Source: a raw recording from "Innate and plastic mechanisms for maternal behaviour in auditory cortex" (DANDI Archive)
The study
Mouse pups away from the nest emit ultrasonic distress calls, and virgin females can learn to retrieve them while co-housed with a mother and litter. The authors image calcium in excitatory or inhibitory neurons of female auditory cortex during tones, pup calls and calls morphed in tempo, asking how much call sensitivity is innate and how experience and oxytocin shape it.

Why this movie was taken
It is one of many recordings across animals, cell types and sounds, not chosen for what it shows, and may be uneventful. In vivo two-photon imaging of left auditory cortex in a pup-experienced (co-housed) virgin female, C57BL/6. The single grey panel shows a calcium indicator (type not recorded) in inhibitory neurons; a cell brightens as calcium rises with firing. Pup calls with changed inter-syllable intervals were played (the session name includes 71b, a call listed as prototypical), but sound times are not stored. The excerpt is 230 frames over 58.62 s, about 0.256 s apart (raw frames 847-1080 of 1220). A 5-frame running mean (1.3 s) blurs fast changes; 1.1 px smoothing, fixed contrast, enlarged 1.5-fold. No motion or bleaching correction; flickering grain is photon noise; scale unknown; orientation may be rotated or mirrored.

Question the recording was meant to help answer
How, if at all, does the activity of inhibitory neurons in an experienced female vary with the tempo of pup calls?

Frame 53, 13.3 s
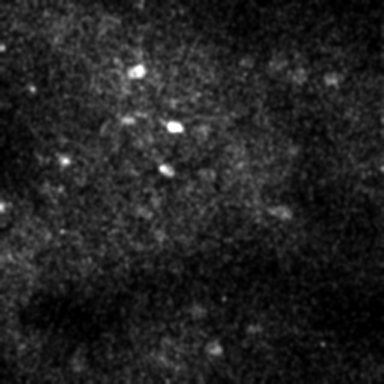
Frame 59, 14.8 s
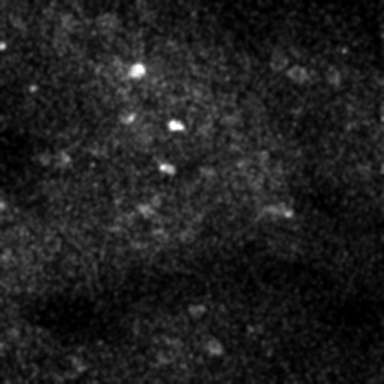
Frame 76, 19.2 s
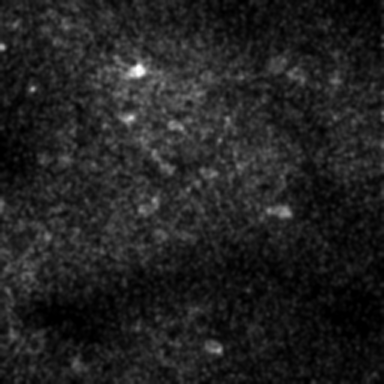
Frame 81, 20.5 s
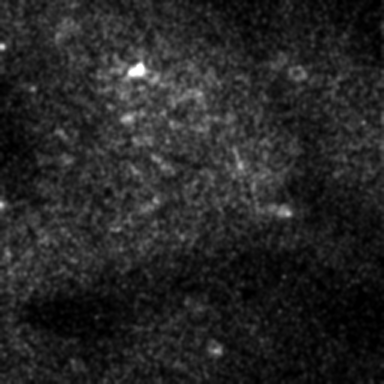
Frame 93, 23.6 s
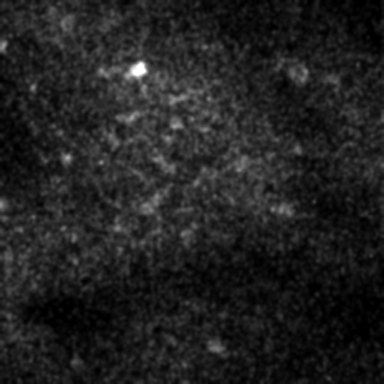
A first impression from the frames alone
Two interneurons stay quiet at the largest network rise and fire in the gap after it, repeatedly. Seen: at the 10.5 s peak, with the mesh brightest and the left-hand soma saturated, the pair is faint. It is bright at 13.3-16.6 s as the mesh falls. The order recurs: mesh near 20-22 s, strong pair by 25 s; mesh 29.5 s, pair 31.7 s; mesh 38.9 s, pair 40.2 s. The mesh is dim while the pair is brightest (13.3, 25.1-26.6 s). Known: interneuron classes inhibit each other (VIP onto SST, for example), and auditory cortex has offset responses. Inference: the pair may be suppressed during the common drive and rebound after it, or be tuned to the end of a call train. Such late inhibition would act on the gaps between call bouts rather than on the syllables. A recurring depth shift is the main rival.

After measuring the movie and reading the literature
One inhibitory cell may brighten after network peaks
In the hearing cortex of a female mouse that had lived with pups, two inhibitory cells brightened 2-4 seconds after four of six network peaks, but only one did so again in a second recording of the same cells, the evidence there is weak, and no link to sound was found.

The tests that would settle cause are missing: sound times, behaviour, depth and cell type are not recorded. The nearest substitute for a sound test came out against offset tuning.

Most labelled processes in this field of inhibitory neurons rise and fall together. The left-hand, edge and brightest cells follow the mesh within about a second. Two cells, P1 and P2, do not. At the largest rise, at 10.5 s, they were faint; about three seconds later they were bright. The first reader saw this correctly. It holds for 4 of 6 mesh peaks: 10.5, 21.5, 29.7 and 38.9 s. At 48.4 s the pair was already high and at 56.3 s almost nothing followed. The lag drifts from about 3 s to zero, and lagged correlation is borderline (p 0.068).

A second recording of the same cells is the best check. P1 rose after 4 of 5 peaks (p 0.019), but p is 0.119 without neuropil subtraction, and only 4 of 10 of its transients fall in the window, against 26% expected by time. P2 rose after 3 of 5 (p 0.18). Lagged correlation is absent for both. The two other cells co-active with the pair do not pass the event test, so no group is claimed. No spot of 110 passed in four other movies.

What remains is a loose bias in one cell, 8 of 10 events, about even odds of being real. The dip at the peak depends partly on subtracting a bright surround (p 0.021 to 0.26). Position steps near 12, 24 and 42 s in this clip leave room for movement, depth or arousal, though P1 also swings fourfold in a motion-quiet stretch. On an inferred 10.24 s trial grid the sister-clip mesh locks and neither cell does; in this clip not even the mesh locks.

Could the processing have made it? The 5-frame running mean is centred, reaching only 0.5 s either side, so it blurs onsets but cannot create a 2-4 s delay. Projection is not involved: this is a single plane. The fixed contrast can saturate bright cells and flatten peaks, not reorder them. The excerpt matters most: 230 of 1220 raw frames hold six peaks, so a chance alignment is easily over-read, and the last event is cut short.

Offset responses in auditory interneurons are known (PMC9525174). The source paper could not be opened and its abstract does not mention this. Suppression, rebound and late inhibition between call bouts are untested.

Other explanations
(a) Chance alignment of independent slow activity with a roughly 10 s rhythm of mesh peaks: about 40%, more for P2. For: few events, drifting lag, failures at 48.4 and 56.3 s, and in 602 only 4 of 10 P1 transients in the window. Against: P1 tops a blind scan in both clips.

(b) Over-subtraction of bright neuropil, making a false dip: contributes, about 10% as sole cause. For: 'low at peak' over both clips falls from p 0.021 to 0.26 without subtraction. Against: the main-clip rise stays without it (P1 p 0.032).

(c) Depth shift or brain movement: about 15%. For: position steps near 12, 23-24.6 and 41-42 s accompany pair changes; structural similarity correlates with the pair (0.49, 0.41); motion model R2 0.28, p 0.07; bright- and dim-epoch templates agree slightly less (0.908) than a shifted split (0.945). Against: swings in a motion-quiet stretch and no P1 rise at the 3 px jump at 30 s in 602.

(d) Movement or arousal driving both image shift and these cells: about 20%, overlapping with a real P1 bias. Untestable without behaviour. Event-triggered motion shows no post-peak rise (0.12, 0.02 z).

(e) Sound-offset tuning: about 6%. Needs sound times. The nearest test came out against it: on an inferred 40-frame (10.24 s) trial grid the mesh locks in 602 (R2 0.69, p < 0.002; peaks at phase 23-26), P1 and P2 do not (p 0.58, 0.41). In this movie not even the mesh locks (p 0.082), and mixed tempi could smear an offset.

(f) Suppression by the shared drive with rebound: about 8%. Needs cell types or perturbation. Against: dip not significant here, absent in P2 in 602.

Percentages overlap, since causes can act together.

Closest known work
Nearest opened: PMC9525174 (in part), onset and offset responses of opto-tagged PV and SST cells in awake mouse auditory cortex. Same: interneuron classes differ in how often they respond after sound. Differs: transient spikes after noise bursts with known times. What would be left as new is only a seconds-late bias in one unlabelled interneuron relative to the local network, with no sound link shown.

PMC5043382 (in part): two-photon off-responses after long tones, with proposed disinhibition. Differs: known sound times, not labelled interneurons.
PMC8673837 (in part): cortical offset responses, larger in fast-spiking cells of the anterior auditory field. Differs: electrophysiology.
PMC4460767 (in part): auditory VIP responses delayed by 7.5-10.6 ms, far shorter.
PMC6751373 and PMC8058405 (in part): movement and VIP activation change auditory-cortex firing with diverse sign; bears on the arousal rival.
PMC13321355 (in part): brain-wide pup-call responses; no match in the passages read.

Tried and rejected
Fixed lag by cross-correlation: p 0.068 here, absent in 602. Locking to the inferred trial grid: absent for the pair in both clips; the same test finds the mesh in 602. A wider post-peak group: withdrawn. R333 and C235 are co-active with the pair (r 0.67, 0.56) but fail the event test (main p 0.066, 0.279; 602 p 0.883, 0.143). Lateral motion as sole cause: p 0.07 and 0.22, not fully excluded. Centroid and width of the pair between epochs: no systematic change. Blind scan of four other movies: none; in the two EV44 clips 4 of 30 and 2 of 30 spots pass p <= 0.025, only P1 in both. Lag windows, neuropil choice and random event times were rerun on review. Last literature searches could not run.

